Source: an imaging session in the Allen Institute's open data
# One grating, many answers: a ring of activity in mouse visual cortex

A mouse early in training could not stop licking. Every premature lick postponed the next change of picture, so the same striped pattern flashed at her for minutes on end, once 927 times in a row. Her primary visual cortex (V1) did not settle on one answer. A group of neurons responded for a few seconds, fell silent, and was replaced by another. For vertical stripes, these groups formed a continuous ring.

The likeliest explanation is that her eyes kept moving the stripes across her retina, and that the cells reported where the bright and dark bars fell. The accident exposes a division of labour with depth. A fast minority of cells in the middle of the column signals the instant the bars appear or vanish. Some slower cells just beneath them seem to carry a negative of the pattern through the blank that follows. Cells near the surface respond weakly until the orientation changes.

## The circuit and the experiment

V1 receives the retinal image through the thalamus, mainly in layer 4, and passes it to layers 2/3 above and layer 5 below. Its classical "simple" cells have separate zones for light and dark. They respond to a grating only at the right orientation and the right phase, meaning the position of the bars within one light–dark cycle. "Complex" cells care about orientation and tolerate changes of phase.

This session followed 4,029 neurons in one four-month-old female mouse. They lay in eight planes, 41 to 320 µm deep, in a column 400 µm wide, each imaged 9.5 times a second. The calcium indicator, jGCaMP8s, was confined to cell bodies and expressed without regard to neuron type, so excitatory and inhibitory cells are mixed. Activity is given as percent change in fluorescence.

A static grating appeared for 250 ms, followed by 500 ms of grey. It was vertical or horizontal (taking 0° as vertical, by convention), each in two versions turned by 180°. Licking after a change of orientation earned water. The mouse licked about once a second and aborted 2,181 of 2,201 trials, so the hour's 4,798 flashes contained only 18 changes. She ran during 91% of flashes, at a median 44 cm/s. Five minutes of grey screen came before and after the task, and a film ended the session. No measurement of eye position was available.

## Identical flashes fall on a ring

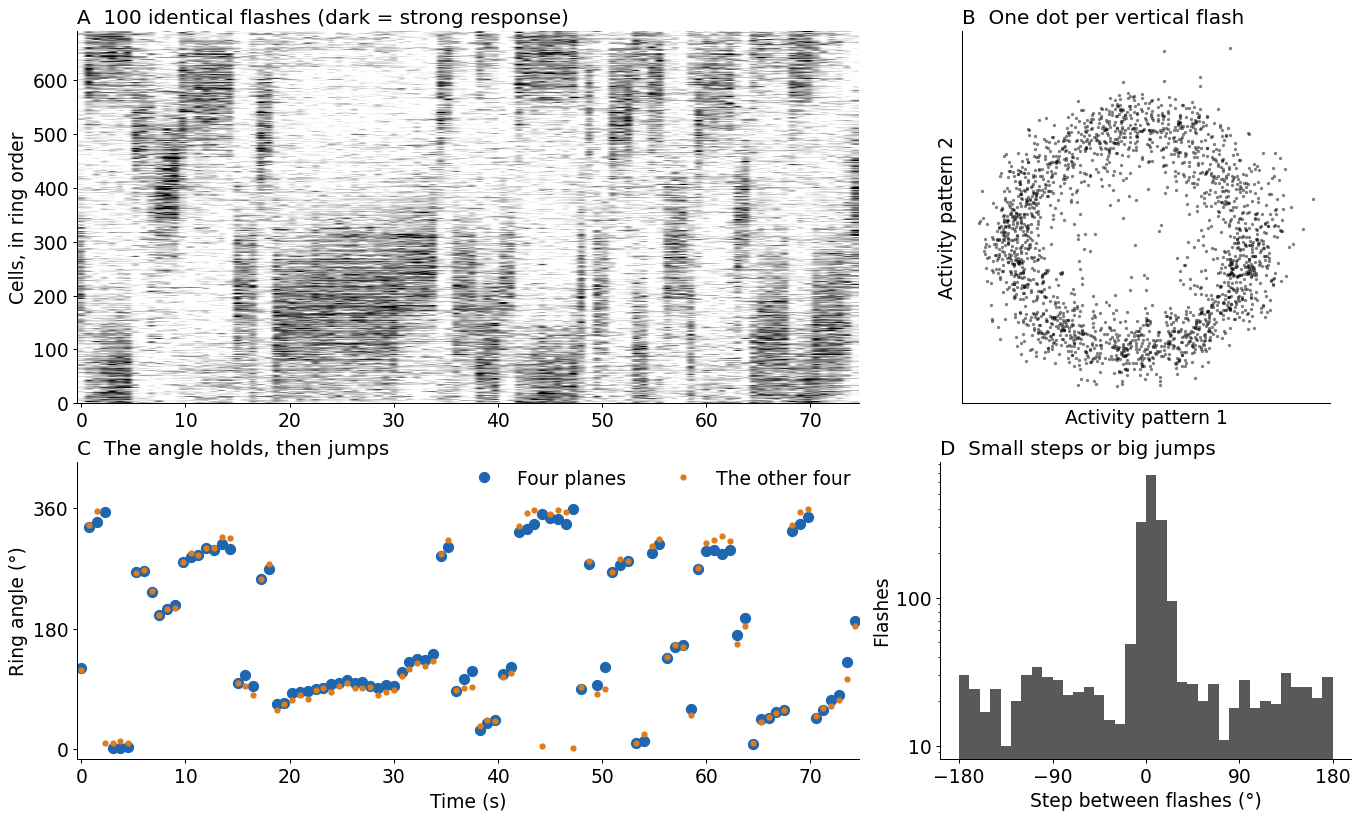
Panel A shows 100 consecutive flashes of one vertical grating, with the active group of cells shifting every few seconds. Across all 2,198 vertical flashes, the two strongest patterns of variation, together 11.5% of the variance, traced a hollow circle (B). Only 1% of flashes fell within half its radius. The strength of the pattern thus stayed fairly constant while its membership rotated.

The column agreed closely on its place on this ring. Two separate sets of four planes gave angles a median of 6° apart on single flashes (C).

In 692 cells, 17% of the total, the angle given by other planes explained more than a tenth of the flash-to-flash variance. No cell reached that level when responses were shifted in time. These tuned cells averaged 33% fluorescence near their preferred angle and 4% at the opposite one, and each covered about a third of the ring. They made up 54% of the cells with a clear average response to the vertical grating. They were commonest in the middle of the column: 5% of cells at 81 µm, 30% at 240 µm and 17% at 320 µm. All angles were represented, and neighbours had nearly unrelated preferences.

Running speed, licking and overall activity together explained at most 7% of position on the ring. The background tissue around each cell carried only 7% as much tuning as the cell. During horizontal flashes, variation along the same two patterns shrank to an eighth, which argues against brain movement.

A ring is what a population of simple cells should produce if the bars slide across their receptive fields, because a shift of one full cycle restores the original image. From here on, the ring angle is called phase. That name is an inference, and the next three findings support it.

## The ring moves like an eye

The phase held, then jumped (C, D). On 29% of steps between flashes it moved by more than 45°, about once every 2.6 s, landing almost anywhere. Otherwise it moved by a median of 7°, and it could hold for 15 s. The small steps ran in one direction 73% of the time. They averaged 12° just after a jump and 2° two flashes later, like an eye settling after a saccade.

Jumps depended on behaviour. They occurred on 40% of steps at a slow walk and 18% at speeds above 50 cm/s. They also left a trace while the screen was still grey. Activity in the last 300 ms of grey distinguished a coming jump from a hold with a score of 0.87 on held-out flashes, where 0.5 is chance and 1 is perfect. Running and licking alone scored 0.64. A shift of the picture on the screen could not easily be announced before the picture appeared.

Horizontal gratings produced no closed ring, but their responses were not constant either. For the commoner version, activity drifted along an open arc and snapped back, carrying about 400 cells with it. The ends of the arc differed about as much as points 100° apart on the ring.

The two horizontal versions, one shown before the other, each drove 346 cells, and only 69 cells responded to both. The switch between them was abrupt. This fits if turning the grating by 180° swaps the bright and dark bars, and if the eye moves too little vertically to blur the difference. For vertical gratings, the four switches of version moved the average phase by 113–174°, and three of four returns to the same version moved it by 17–43°. That is weaker evidence, because the fourth return moved it by 129°, and two runs of one version 45 minutes apart differed by about 170°.

Other work shows that head-fixed mice make saccades almost entirely in the horizontal direction (Zahler et al., 2021). Their saccades average about 10° of visual angle and activate V1 even on a grey screen, through input from the pulvinar nucleus of the thalamus (Miura and Scanziani, 2022). Saccades would therefore explain the jumps, their advance trace, and the difference between vertical and horizontal stripes. They would have to be unusually frequent, however. The jumps came 23 times a minute, whereas that study counted about 3 saccades a minute in head-fixed mice and 44 in freely moving ones.

## Fast cells treat a vanishing grating as its opposite

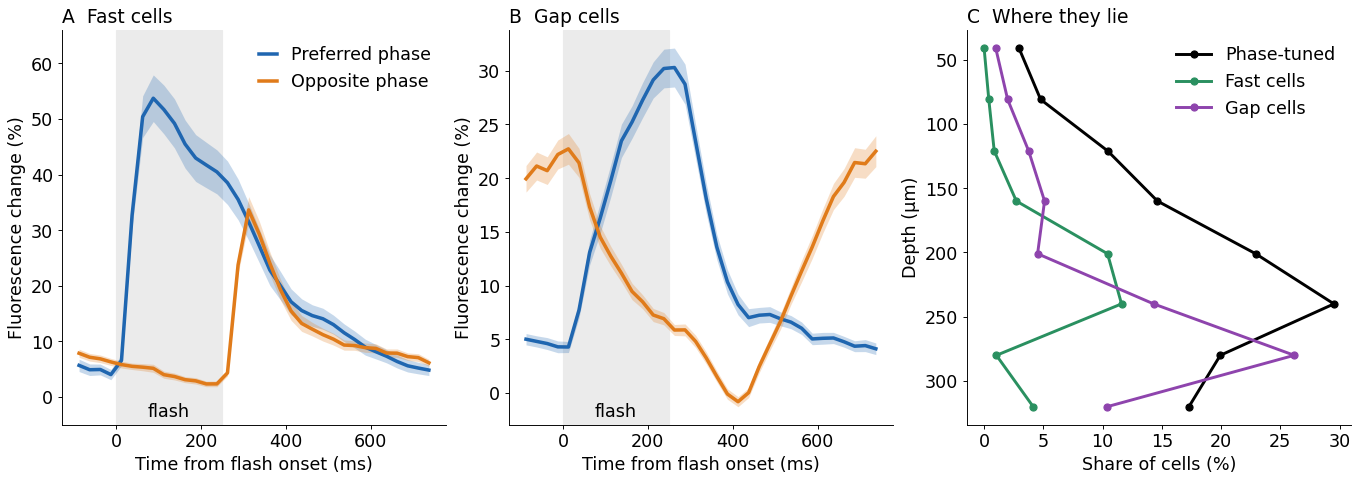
A set of 184 cells gave a sharp response, a rise of more than 10%, when the vertical grating disappeared at a particular phase. Of these, 151 also had a clear phase preference at onset, and in 141 the two preferences were more than 135° apart. The median separation was 167°. Such a cell responds when its preferred bars appear, and again when the opposite bars vanish (A). The second response was about two thirds the size of the first.

These cells were quick. Those among the tuned cells reached half their peak about 47 ms after onset, against 89 ms for other tuned cells. The difference is more certain than the absolute times. They also occupied a narrow band (C). They made up 11% of cells at 201–240 µm, under 1% at 121 µm and above, and 1% at 280 µm.

The horizontal gratings provide a check that does not depend on the ring. There, 179 cells responded sharply to the disappearance of one version, and 94% of them responded better to the appearance of the other. They clustered at the same depths.

This is how a nearly linear detector of light change behaves. When a dark bar turns grey, that patch brightens, just as it does when grey turns into a bright bar. Direct input from transient ON and OFF thalamic cells is the probable source. The band is shallower than the usual depth of layer 4, and its cell bodies (median area 82–89 µm²) were about the same size as those just above. However, larger ones at 320 µm (115 µm²) hint that layer 5 begins there. The band may therefore be the thalamic input layer, though no marker confirms this.

## Some deeper cells carry a negative through the blank

The grey interval was not silent. Population activity dipped about 160 ms after each flash ended. Then 380 cells climbed by more than 10%, and did so mainly after one phase. Part of the climb was recovery from the dip, but it went well past their resting level of about 9% on a steady grey screen. These "gap cells" peaked just below the fast band, making up 14% of cells at 240 µm, 26% at 280 µm and 10% at 320 µm, but at most 5% higher up. Only six were also fast cells, although a cell still fading from a sharp response could hardly qualify.

About half of the gap cells, 193, also had a clear phase preference during the flash. In 144 of them the gap preference was roughly opposite, and in only 10 was it the same. The reversed share is approximate, and falls to about half or less if fluorescence lingering from the flash is counted as gap activity. At their preferred phase the reversed cells rose slowly to 30% during the flash. After the opposite phase they rose to 22% during the grey, until the next flash cut them off (B). Their activity on a blank screen thus resembled their response to the previous grating with bright and dark exchanged. The other half of the gap cells showed clear phase tuning only in the blank.

The flash just past influenced the climb five to six times more than either the coming flash or the one before. That suggests an after-effect, though it cannot exclude anticipation, since the last flash is also the best forecast of the next. The climb was already about four fifths of full size after a single flash at a new phase, so it needed little repetition.

Flashed gratings are known to evoke a late, orientation-selective response in mouse V1, beginning about 0.4 s after the flash (Funayama et al., 2015). The late activity here has similar timing, and in many cells it retains phase with the sign reversed. One guess is a negative afterimage, created by local adaptation in the retina and relayed by sustained thalamic cells. Another is rebound from cortical inhibition driven by the opposite phase. The session cannot separate them. In either case, two neighbouring populations reported the same disappearance, one within tens of milliseconds and the other over half a second.

## A new phase is not a new stimulus

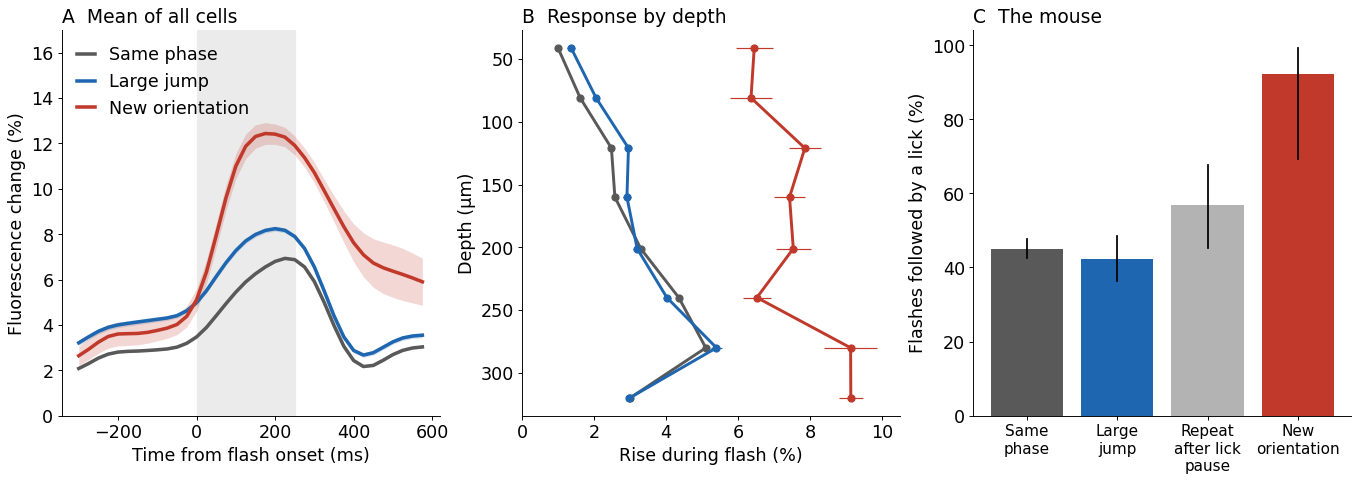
A large jump, of more than 120°, reshuffled the active cells almost as thoroughly as a real change of orientation. Activity patterns on consecutive flashes correlated at 0.40 when the phase held, 0.14 after a large jump and 0.11 after a change. If responses weakened simply because the same cells had just fired, a jump should have restored them.

It did little. The average cell rose by 3.2% during a vertical flash at a held phase and by 3.4% after a large jump. It rose by 7.6% when the grating had just changed to vertical (A). Jumps did lift overall activity by about a quarter, but that lift was already present in the preceding grey. Tuned cells reached the same level at their preferred phase, 35%, whether the previous flash had driven them or had been at the opposite phase.

Across all 18 changes, the response was 2.5 times that to later repeats of the same grating, and it was larger in 17 cases. It preceded the lick, and it was as large without the five changes that brought free water. Repeats during running and after a pause in licking showed no such boost.

Depth mattered (B). A new orientation drove all planes fairly evenly, whereas the rise to vertical repeats grew from 1% at 41 µm to 5% at 280 µm. Over all changes, the change response was 3.8 times the repeat response at 41–121 µm, 1.5 times at 240 µm and 3.3 times at 320 µm. A large jump gave the upper planes only a 1.2-fold gain. These upper cells were capable of steady visual responses: about half of those at 81–121 µm followed the film reliably.

Hundreds of further repeats added little. In the 11 longest runs, the rise per flash fell by a statistically uncertain 13% from early to late, while the absolute level during flashes rose by 8%. The early part of the decline is hidden, because the mouse stopped to drink after nearly every change.

Nor did jumps make the mouse lick (C). She licked after 45% of held flashes and 42% of large jumps. She caught 12 of the 13 changes that required a lick, against 57% licking on repeats after a similar pause. That suggests some real detection beneath her impulsiveness, though on few trials.

The suppression of repeats therefore seems tied to orientation and largely indifferent to phase, and it is weakest near the presumed input layer. Inhibition or feedback from cells that pool over phases could produce this. A simpler rival is slow adaptation: the ring visits every phase within a minute or so, which may keep all the vertical-preferring cells adapted. The first flash of the session, after five minutes of grey, was as effective as a change (7.2%), so release from adaptation may be enough without any signal of surprise.

## Cells keep their phase while the population seems to drift

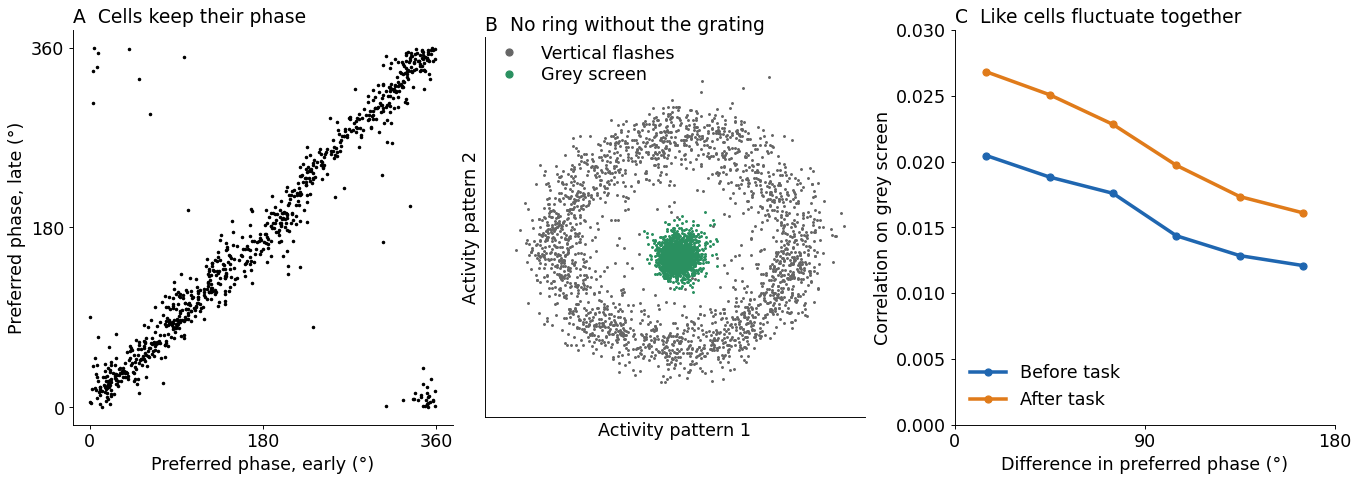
Among 803 cells tuned early in the task, preferred phase, measured against the rest of the population, differed by a median of only 9° in a late period centred 37 minutes later (A). In 97% it stayed within 45°. The depth of tuning fell by 13%. Preferences also agreed to a median of about 10° between running and standing still.

Without knowledge of the ring, the same cells could look unstable. In the worst case, their average responses in two runs of the identical grating, 34 minutes apart, correlated at only 0.46. The two runs had dwelt on different phases. With all phases weighted equally, the correlation was 0.86. Across the four longest runs of that grating, correlations went from a range of 0.46–0.91 to 0.86–0.97.

Most of the apparent drift thus reflected which part of the ring was being visited. Fixed receptive fields under a slowly shifting gaze would produce exactly this. A preprint on marmoset V1 likewise attributes nearly all shared variability across repeated flashed images to small eye movements (Ressmeyer et al., 2026).

## Without a stimulus, only a faint trace of the ring remains

Some circuits, such as those for head direction, sustain a ring of activity without sensory input. This one did not. During the long grey periods, activity stayed near the centre, with fluctuations about a tenth of the ring's radius (B).

Those small fluctuations still followed the ring's order (C). Before the task, cells in different planes with matching preferred phases correlated at 0.020, and cells with opposite phases at 0.012. The difference is tiny but more than 15 times the scatter obtained by shuffling preferences. It survived the removal of running and population-wide activity. After the task the values were 0.027 and 0.016, a similar proportion. Opposite-phase cells were about as correlated as cells preferring different orientations, so sharing an orientation counted for little without sharing a phase.

The arrangement therefore existed before that day's flashes, although the mouse had presumably seen gratings in earlier training. Shared thalamic input could create it, especially as a grey screen is not darkness. So could the known tendency of similarly responding V1 neurons to connect to each other (Ding et al., 2025).

## What this column suggests

In this one mouse, the middle depths kept a precise, stable account of what appears to be bar position on the retina, even after hundreds of repeats. That account was rewritten every few seconds, yet the average rise evoked by each flash and the animal's licking hardly registered it. Both registered a new orientation. A plausible guess is that a downstream area could solve this task by setting a threshold on the total activity of the upper layers, which was about 30% higher after a large jump but more than doubled after a change. Eye tracking, together with phase shifts made on the screen while the eye is still, would test both the origin of the ring and that guess.

